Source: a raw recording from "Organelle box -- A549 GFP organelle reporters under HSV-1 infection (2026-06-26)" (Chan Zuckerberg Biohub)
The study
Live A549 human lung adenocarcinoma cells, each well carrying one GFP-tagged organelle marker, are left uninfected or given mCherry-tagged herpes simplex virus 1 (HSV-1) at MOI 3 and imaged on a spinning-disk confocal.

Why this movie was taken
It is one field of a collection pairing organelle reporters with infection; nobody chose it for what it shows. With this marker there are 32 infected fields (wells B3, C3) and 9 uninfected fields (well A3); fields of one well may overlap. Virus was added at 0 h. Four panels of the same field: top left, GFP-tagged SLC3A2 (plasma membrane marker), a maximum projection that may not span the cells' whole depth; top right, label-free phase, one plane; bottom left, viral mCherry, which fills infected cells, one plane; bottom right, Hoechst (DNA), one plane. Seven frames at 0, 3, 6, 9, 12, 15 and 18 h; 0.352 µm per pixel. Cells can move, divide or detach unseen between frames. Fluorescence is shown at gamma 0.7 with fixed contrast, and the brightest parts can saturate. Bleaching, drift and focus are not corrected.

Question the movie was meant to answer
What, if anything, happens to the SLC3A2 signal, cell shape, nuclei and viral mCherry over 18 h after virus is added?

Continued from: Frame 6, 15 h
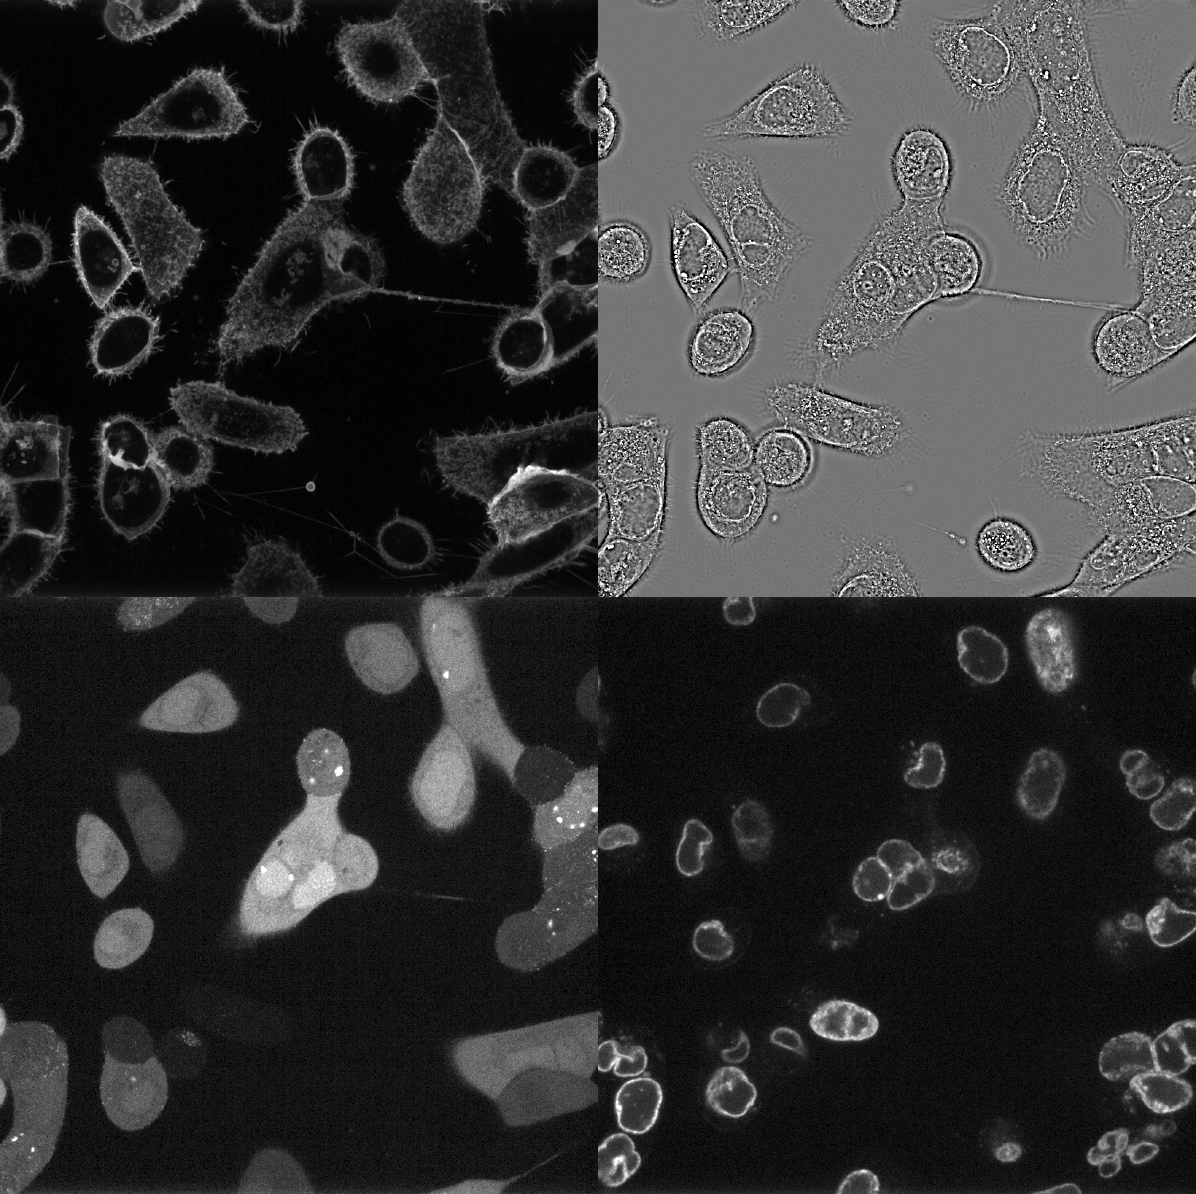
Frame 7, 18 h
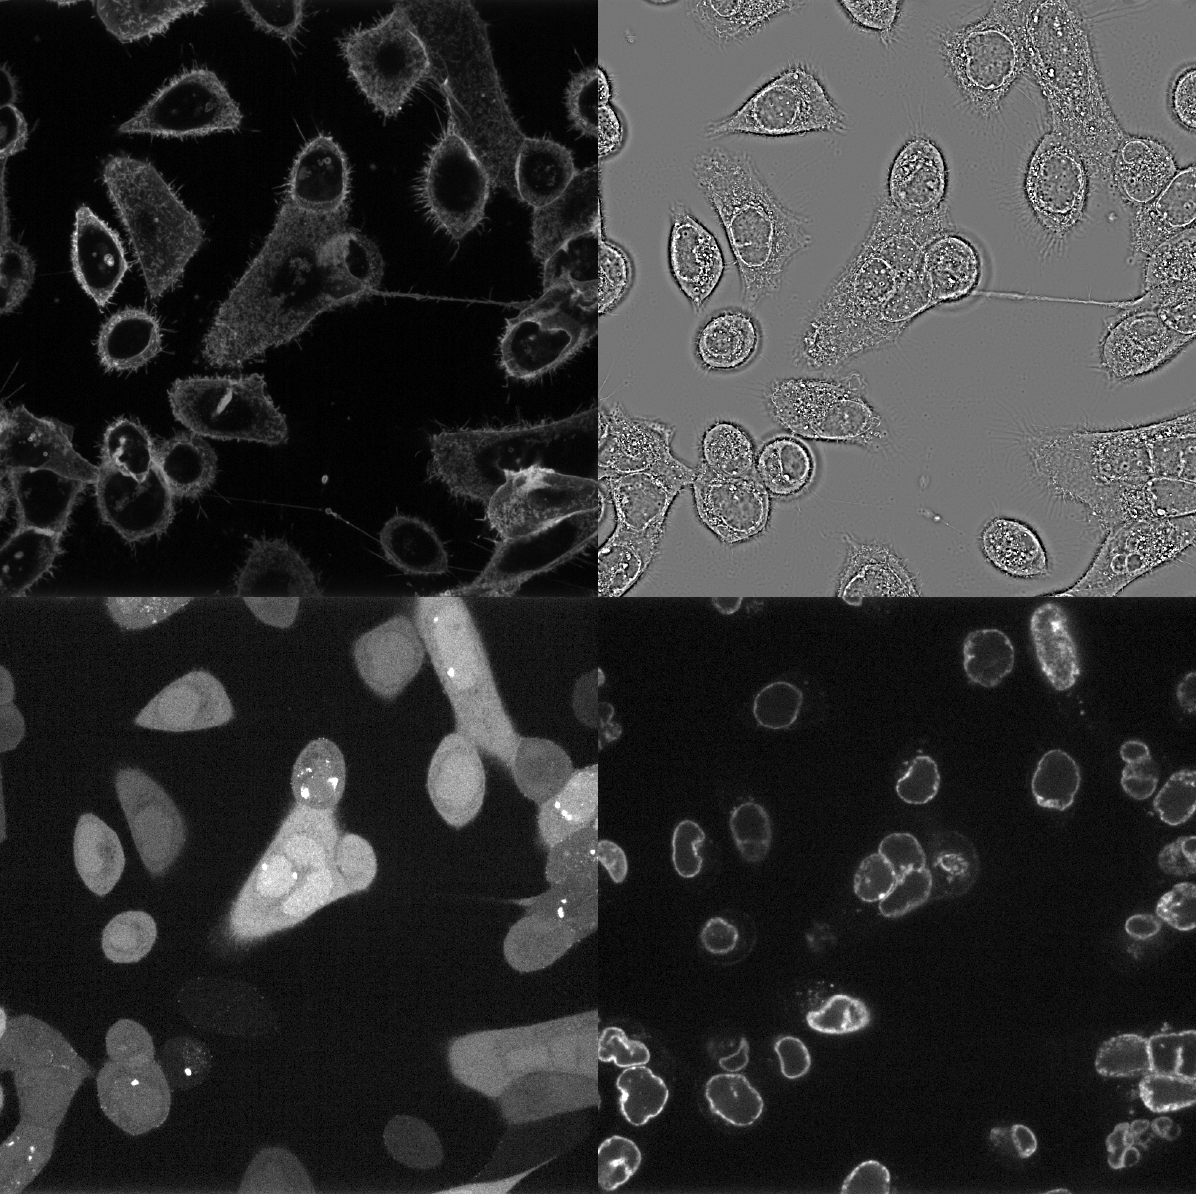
Infection is now reaching the last slow cells, while expression in several early ones levels off. The branched cell's mCherry has not clearly risen, but the small cell atop the oval infected cell has nearly caught up with it, and the lone round cell near the bottom has become faintly positive, with a rim-like nucleus, and has begun to elongate.

The late bright-nucleus cell makes the order clearest: its chromatin has collapsed into a thick, uneven shell around a large void while mCherry remains barely detectable. In this cell at least, nuclear remodelling outpaces the reporter. One upper-right nucleus still keeps internal DNA although its mCherry is strong and still rising. Its neighbour below, whose nucleus is now an empty shell, has pulled in its flat surface and hangs on by SLC3A2-positive fibres, so retraction continues even late.

Foci have enlarged beside the nucleus of the cell above the branched one, and granules in the oval cell's neighbour now include one bright focus, probably from aggregation or viral assembly.

SLC3A2 still marks every surface, but the late cell has gained an elongated internal patch and a right-hand cell a looped one, suggesting folded or internalised membrane. A mCherry-poor border still separates the branched cell from its partner, weakening the fusion idea. Most cells remain attached, without obvious lysis.

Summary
HSV-1 turns A549 cells into virus factories: viral genes are expressed in nuclei, host chromatin yields to replication compartments, and viral products remodel the cytoskeleton and membranes. At 0 h the cells were mostly flat, with oval, DNA-filled nuclei and no detectable mCherry. From 3 to 6 h many narrowed or rounded, leaving SLC3A2-positive fibres, while mCherry was faint in only a few. By 9 h about fifteen cells were labelled and chromatin was moving to the nuclear rim. From 12 to 18 h mCherry rose in most cells and appeared in slow ones, possibly by secondary spread. It concentrated in the branched cell's DNA-poor nuclear interiors, probably viral replication compartments. By 18 h most nuclei were rim-like and the median nuclear outline had grown from about 180 to 250 µm². SLC3A2 still outlined the cells, with internal patches in many. Some retracted cells re-spread by 12 h, while another retracted as late as 18 h; most remained attached without obvious lysis. The branched cell may have formed by a merger between 3 and 6 h; later fusion with its round partner is not supported.

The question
The movie answers much of this once compared with three uninfected fields of one well. The mCherry rise is clear: none at 0 h, few cells at 6 h, about fifteen at 9 h and most by 15–18 h, at unequal levels; uninfected cells never gained it. Chromatin margination and nuclear swelling are also clear, with one mCherry-positive exception at the upper right; uninfected nuclei stayed filled, without sustained enlargement. Cells retracted by 6 h, before most showed mCherry, and SLC3A2-covered area fell from 77% to 44% of the field by 18 h. Infected fields of both wells did the same, whereas uninfected cells spread, divided and covered nearly the whole field, so the retraction is very probably caused by infection. SLC3A2 stayed at the surface, its stippled sheets giving way to spiky rims by 6 h and internal patches, small at 9–12 h, becoming prominent at 15–18 h. Recorded SLC3A2 per nucleus fell about threefold while uninfected cells showed no comparable loss, so bleaching is an unlikely cause. Whether protein was lost is unresolved: tall cells exceed the projection, and the branched cell, which stayed flat, showed no clear dimming of its surface from 6 to 18 h.

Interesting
1. Chromatin and reporter are uncoupled. The cell above the branched one has a rim-like nucleus at 6 h without detectable mCherry, and the bright-nucleus cell collapses its chromatin by 18 h with barely any, while an upper-right cell keeps internal DNA despite strong mCherry. Cells may differ in replication timing, or mCherry may lag differently. The contrast is clear, but from three cells. Image a replication-compartment marker such as ICP8 frequently, with and without a viral polymerase inhibitor.

2. SLC3A2 patches overlie or adjoin nuclei in the branched and late cells at 15–18 h. Similar patches occur in other infected fields and are not evident in uninfected ones, though hollow, tall cells make them easier to see. In other work, HSV-1 recruits CD98hc to the nuclear membrane, where it aids viral egress (PMC8146395). No complete nuclear rim is visible here, so this link is a low-confidence guess; surface folds or endosomes are equally possible. Test with full z-stacks and lamin and endosome markers.

3. The first mCherry-positive round cell, seen at 3 h, is no longer found as a separate cell at 6 h, when the branched cell beside its former place is the brightest and has an extra ring-like nucleus of matching DNA content. Cell merger is plausible but of moderate to low confidence, because a lobe pinching off or unseen movement in the 3 h gap could mimic it. Test with minute-scale imaging and mixed cells carrying two nuclear labels.

4. Cytoplasmic mCherry foci enlarge from 12 to 18 h above the branched cell and appear in the right-hand cluster. Growth is fairly certain, identity unknown: aggregates, lysosomes or assembly sites. Test with capsid, Golgi and lysosome labels or correlative electron microscopy.

